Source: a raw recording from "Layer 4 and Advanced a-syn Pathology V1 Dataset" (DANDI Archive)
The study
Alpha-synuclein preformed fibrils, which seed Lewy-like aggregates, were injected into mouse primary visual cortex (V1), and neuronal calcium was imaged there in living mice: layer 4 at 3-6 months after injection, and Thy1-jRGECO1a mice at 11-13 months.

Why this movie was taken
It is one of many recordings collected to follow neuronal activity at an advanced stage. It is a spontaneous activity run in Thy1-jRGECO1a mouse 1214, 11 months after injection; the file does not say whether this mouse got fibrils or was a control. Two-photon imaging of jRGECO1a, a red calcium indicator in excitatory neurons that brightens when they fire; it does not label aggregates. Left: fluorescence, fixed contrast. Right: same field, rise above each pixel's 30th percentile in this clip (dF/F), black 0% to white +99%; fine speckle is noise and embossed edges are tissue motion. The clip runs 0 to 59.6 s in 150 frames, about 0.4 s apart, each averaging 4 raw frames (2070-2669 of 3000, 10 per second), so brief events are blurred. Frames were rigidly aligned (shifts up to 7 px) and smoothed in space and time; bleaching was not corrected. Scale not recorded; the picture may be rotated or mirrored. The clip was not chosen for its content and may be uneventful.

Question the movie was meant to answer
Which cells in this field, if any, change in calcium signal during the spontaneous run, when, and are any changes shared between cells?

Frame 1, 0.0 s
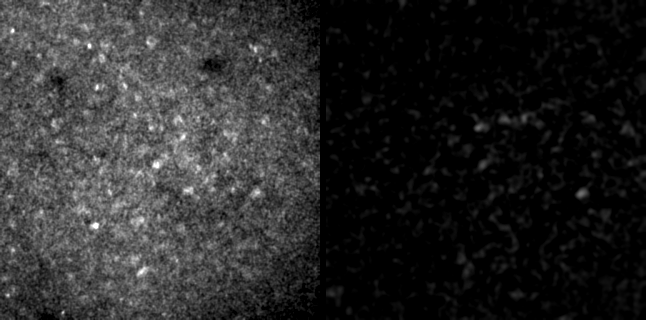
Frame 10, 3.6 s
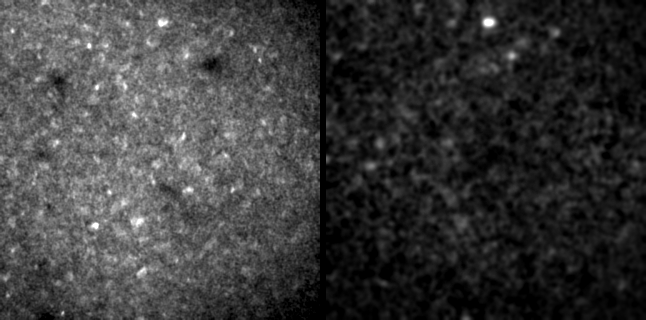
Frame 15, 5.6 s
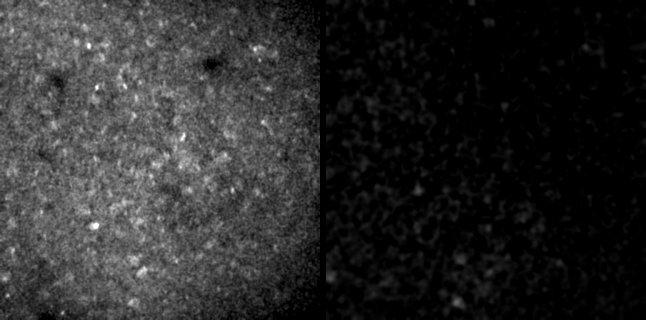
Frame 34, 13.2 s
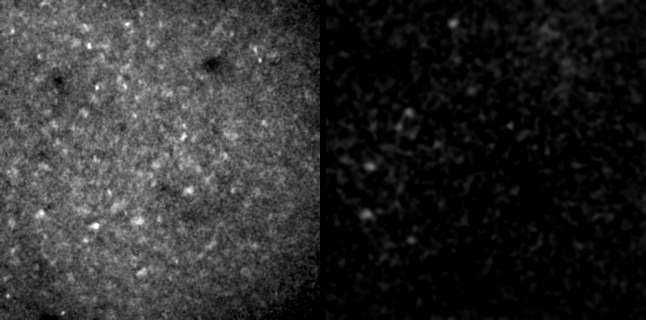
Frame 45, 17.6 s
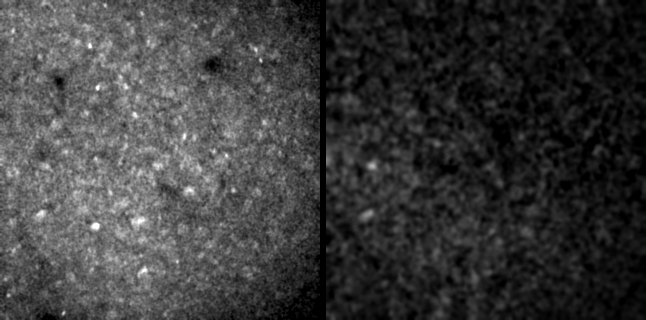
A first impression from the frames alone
The same central set returns together at 0, 18.4-19.2, 22.0 and 34-47.6 s, so the long spell looks like the last of several reappearances. Seen: in the close-ups, the compact body and the central soma are weakly raised at the same two sites at 0.0 s. All three sites are faint at 18.4 s, the two main sites are raised again at 19.2 s and stronger at 22.0 s, and the set is present from 34.0 to 47.6 s. One member of the 18.8-19.2 s pair also returns at 22.0 and 34.0 s. The notes treated the 22.0 s soma and the 33-47 s soma separately, but their positions match. Inference: this could be a recurring local ensemble (shared input or recurrent coupling) that finally enters a sustained state. The rival is a recurring imaging depth, since structure at 19.2 and 22.0 s looked alike. Against depth alone, the members differ in relative strength at each return, and the compact body is present at 30.4-32.0 s while the central soma is low.

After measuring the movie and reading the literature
Returning cell group mostly follows apparent depth shifts
Two spots in one mouse's visual cortex brighten together on four occasions in a one-minute clip, and on all four the background far from them changes in the same way, so a shift in imaging depth, which could not be measured directly, is a likelier main cause than a special group of cells.

Depth could not be measured: there is no z-stack or second channel, and the full raw run is unavailable. What follows is an inference from background structure in one 60 s clip of one mouse, with only four events.

The first reader saw a central set returning at 0, 18-19, 22 and 34-47.6 s and proposed a recurring ensemble that entered a sustained state. Four of four returns are present, but in two of three sites. The soma and the compact body rise together (r 0.91, top pair among 119 sites). The touching body is raised in two of four. The long spell starts at 29.2 s, and its flat top is partly display clipping.

The reader's decisive test was a depth index from silent structure. I built one from quiet pixels at least 60 px to either side of the group. All four returns lie above 0.3, as do 98% of set-on frames. It correlates 0.88 with each site, and 0.83 with brightness removed; before 29 s alone r is 0.62 and 0.64, reached by none of 61 shifts. Both sides of the field agree, and dimming and dark pixels follow, which excitation alone would not predict. Lateral shift is at most 0.5 px.

Several measurements go against a pure depth account. Two of six index episodes lack the set, and a stricter threshold misses 0 s. At 50-52 s the index is raised without the soma; at equal index the soma is larger at 22 than at 18.8 s. In the grating run of the same field the index has under half its main spread, yet correlates 0.47-0.56 with the soma, so it may include activity or arousal. Soma and compact body keep residual correlations of 0.39-0.58, and r 0.47 in the grating run.

The sustained ensemble still fares worse. Within the 29.5-48 s spell the residual is -0.14, the touching body has none, and in the one comparable run (0 of 1) the soma fires separate events of at most about 2.4 s, unrelated to the touching body (r 0.01). Stimulus differs there.

Processing could contribute: averaging four raw frames plus temporal smoothing blends brief depth jumps with calcium events; taking 600 of 3000 frames sets the 30th-percentile baseline; rigid alignment cannot correct depth. A single imaging plane is what allows depth to mimic activity.

PMC7318612 already shows depth-driven shared brightness in awake V1. No new biology is left. The record does not report this, and no source paper was found.

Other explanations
1. Recurrent ensemble entering a sustained state (as proposed): about 5%. For: residual soma-compact r 0.51 after five structural components (99.7th percentile of pairs), 0.39 by structural nearest neighbours (1.8% of shifts reach it), and 0.56 before 53 s and 0.58 before 29 s after a quadratic index. Against: residual -0.14 within the 29.5-48 s spell; touching-body residuals -0.06 and -0.12; no three-site set in the 1 comparable run.
2. Genuine co-activity of soma and compact body only (shared input, or parts of one neuron), added to depth: about 15%. For: the residuals above, and r 0.47 (92nd percentile), residual 0.31 (95th), in the grating run. Against: -0.14 within the spell; incomplete depth correction can leave correlation; gratings can drive both.
3. Arousal or neuropil state moving both the sites and the index: about 10%. For: the grating-run index-soma correlation of 0.47-0.56. Against: mean brightness removed changes little, 0.88 to 0.83; dimming pixels follow. Behaviour is not stored.
4. Bleaching, lateral drift or display alone: under 1%. Lateral shift correlates only -0.28 and -0.09 with the soma; clipping shapes the plateau, not the returns.

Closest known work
Nearest: PMC7318612 (opened; a check found no match). z-shifts of several microns in two-photon recordings from awake mouse V1 change ROI brightness and apparent correlation with running; two ROIs changed together on a downward focal displacement without locomotion. Same: shared brightness changes from depth. Differs: synaptic boutons, green indicator, depth measured from dye-filled vessels; it says somata are less affected. Nothing is left as new beyond one more, unmeasured, example in another indicator.
PMC8376248 (opened): spontaneous ensembles in mouse visual cortex, multiplane imaging. Same: the kind of claim proposed. Differs: ensembles defined statistically and tracked over weeks.
PMC8643497 (opened): striatal fibrils, S1 imaging; pairwise correlation raised during whisking, not when stationary. Differs: area, injection site, known groups.
PMC6181368 (opened): Thy1-jRGECO1a lines, half-decay 110-180 ms, so slow indicator decay does not explain a roughly 19 s spell. Differs: no fibrils, grating responses.
PMC4338011 (search abstract only): V1 correlations under isoflurane; not opened.

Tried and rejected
Lateral motion: at most 0.5 px in every frame before 53 s. Local-only change: remote halves agree. Mean brightness or slow trend as the link: survives removal. A single-number depth rule: fails in 2 of 6 episodes and at 50-52 s. One structural PC as a specific test: site correlations are mixed in sign and |r|>0.6 also occurs in 17% of sites in rec_16238561 and 29% in rec_16238510. Counting other sites with the index: 19 of 118 have r>0.6 and 14 have r<-0.4, but some sites may overlap the index pixels. Five components may absorb some true activity. Matching rec_16238565 to this field failed (r -0.11).

